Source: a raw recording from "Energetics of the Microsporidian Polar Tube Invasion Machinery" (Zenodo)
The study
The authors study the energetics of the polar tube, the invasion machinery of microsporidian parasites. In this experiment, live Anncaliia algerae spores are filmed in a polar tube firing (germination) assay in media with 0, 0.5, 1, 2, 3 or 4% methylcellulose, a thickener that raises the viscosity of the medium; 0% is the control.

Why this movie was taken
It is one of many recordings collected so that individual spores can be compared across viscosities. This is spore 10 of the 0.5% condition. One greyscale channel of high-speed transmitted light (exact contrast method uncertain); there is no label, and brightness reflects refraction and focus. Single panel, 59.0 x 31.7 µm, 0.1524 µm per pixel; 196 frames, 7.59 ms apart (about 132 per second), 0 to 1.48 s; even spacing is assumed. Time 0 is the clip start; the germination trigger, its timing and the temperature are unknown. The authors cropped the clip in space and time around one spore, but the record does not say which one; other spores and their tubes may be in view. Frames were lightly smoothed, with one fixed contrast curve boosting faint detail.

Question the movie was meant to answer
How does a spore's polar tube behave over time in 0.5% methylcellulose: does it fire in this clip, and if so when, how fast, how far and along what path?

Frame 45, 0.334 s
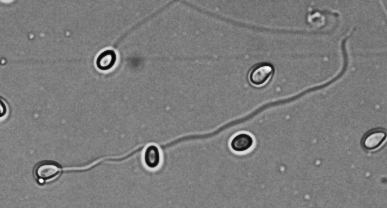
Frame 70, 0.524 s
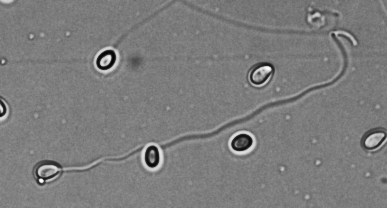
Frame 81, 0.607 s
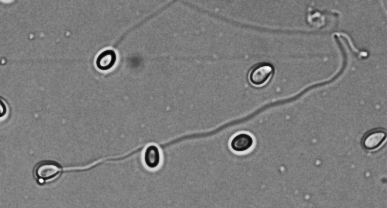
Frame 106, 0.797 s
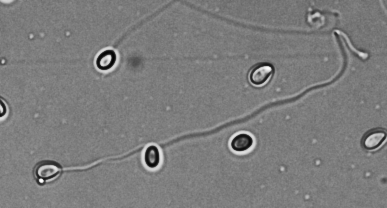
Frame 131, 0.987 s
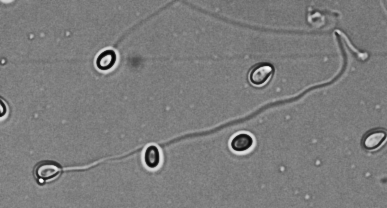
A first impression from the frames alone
Tip, tube and spore interior change together when the club appears. Seen: ordered by shape, within about 30 ms near 0.68-0.70 s the hook goes from a smooth arc to a thinner S and the club forms. The notes measure about 10% contrast loss and up to 0.3 µm shift in the tube, and a deeper dark patch in the spore, with neighbouring spores unchanged. Inference: a change at the tip was felt tens of micrometres away, as expected if the spore and tube form one pressurised compartment that depressurises, or if refractile cargo moves along the tube. If so, tube contrast could be a label-free reporter of pressure or filling.

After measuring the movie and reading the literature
Firing tube dims when cargo leaves its tip
Within about 15 to 30 thousandths of a second of a blob forming at the tip of a microsporidian's injection tube, the whole tube becomes slightly fainter and shifts, and the inside of the spore changes, while neighbouring spores and an older tube do not; larger dimming accompanied cargo exit in all five other movies opened.

Untested first: no movie without cargo exit was opened, and neither tube diameter nor pressure was measured, so the cause below is inference.

A microsporidian spore infects by everting a long, thin tube and driving its contents through it. The reader claimed that when a club forms at this tube's tip, the tube and spore interior change too. They do. The stored frames are locally out of order. Sorting by tip shape alone also smooths the tube and spore signals, so sorting did not create the change. The club forms near 0.68-0.70 s. Contrast, measured after removing sideways motion, falls in 11 of 11 segments, by 4-21%, median 9%; two segments are weak. The tube shifts up to 0.2 um at once and shortens about 0.5%. A dark patch in the spore deepens over the same frames, on a slow earlier trend. Neighbour spores stay within 0.3% and an older tube within its noise. Cropping, smoothing and the fixed contrast curve act on every frame alike, so they can distort the size but not make a step in one tube. A single focal plane cannot exclude some local defocus.

Dimming with cargo exit appears in 5 of 5 other movies opened, measured in full in three. In one 0.5% spore the tube falls to about half contrast and straightens while an older tube is unchanged. In a 0% spore a stronger dimming runs from spore toward tip over about three frames.

Several measurements went against a simple story. The spore-to-tip order is clear in 1 of 3 movies, partial in one and opposite in one. Length/chord falls in 2 of 4 and does not in the other two. In 0.5% spore 8 straightening comes before most dimming. The spore interior lags exit clearly in only one spore. Focus confounds 0.5% spore 2.

My reading is that cargo release lets a distended, filled tube partly empty and recoil. Both of the reader's options, pressure and cargo movement, remain possible and may act together; calling contrast a pressure gauge is not supported.

The source paper, as far as read, models negative pressure and buckling but does not mention dimming. The nearest paper, PMC10931468, shows wide filled and narrow empty tubes in another species, proposes recoil, and reports shortening after cargo emerges; shortening is also known in this species. What is left as new is the live timing of dimming against exit. The next test is the dimming in spores that release no cargo.

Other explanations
1) Pressure release alone. For: near-simultaneous step over nearly 50 um and spore change within 1-2 frames in the main movie. Against: spore-to-tip dimming in 0% spore 14 and dimming while the ball still grows in 0.5% spore 1. About 15% as sole cause.
2) Departure of refractile cargo with tube width unchanged. For: the same sweep. Against: slight shortening and straightening in some movies. About 12%; brightness cannot separate it from thinning.
3) Local defocus as the tube moves. For: lateral shifts occur, the 7-12 um piece where contrast reverses sign changes most, and in 0.5% spore 2 the neighbour changes appearance too. Against: R2 at least 0.98 and all 11 segments fall. About 7%.
4) Global focus or lamp change in the main movie. Against: neighbours within 0.3%. Below 1%. In 0.5% spore 8 two neighbour spores are flat and one falls about 4%, far less than the tube.
5) Splice or frame-order artefact. Order is wrong, but sorting leaves the step and the effect recurs in movies with no flagged timestamp lag. Below 1%.
6) Spore wall buckling as trigger. Not excluded. In 0% spore 14 the interior change is half-way at frame 171, after the ball at 166; in 0.5% spore 8 and the main movie it is concurrent within a frame or two.

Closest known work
Nearest, PMC10931468 (opened): Vairimorpha necatrix. Same: cargo-filled tubes over 120 nm wide, empty tubes narrower with thicker walls, recoil proposed; phase-contrast movies at 15 frames per second show shortening after cargo emerges, and no length decrease in events without ejected sporoplasm. Differs: the width evidence is static and from another species; no live dimming or its timing.
PMC7526891 (opened): A. algerae and others. Same: tubes shorten after ejection (A. algerae 3% at 3 s; E. hellem 24%, spread along the tube), citing Frixione 1992 (not opened). Differs: no contrast or spore-interior measurement at exit.
PMC10942582 (opened): source; buckling and negative-pressure model of expulsion; no dimming in passages read.
PMC10865828, PMC10381864, PMC12585474: search results only, not opened.
Left as new: the live, millisecond timing of tube dimming against exit.

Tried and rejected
Raw frame order: locally scrambled, replaced. Unaligned contrast: replaced by aligned amplitude. Global dimming: rejected by controls. Front in the main movie: not resolved. Straightening as a general mark: fails in 2 of 4 measured. Spore-to-tip order as a general mark: fails in 0.5% spore 8. Traces in the 1% movie from frame 188 and 0.5% spore 1 from frame 167: failed or met the moving spore, not used. Spore 8 interior after frame 102: spore moves, not used. Not run: a movie without cargo exit, the 4% condition, width measurement.

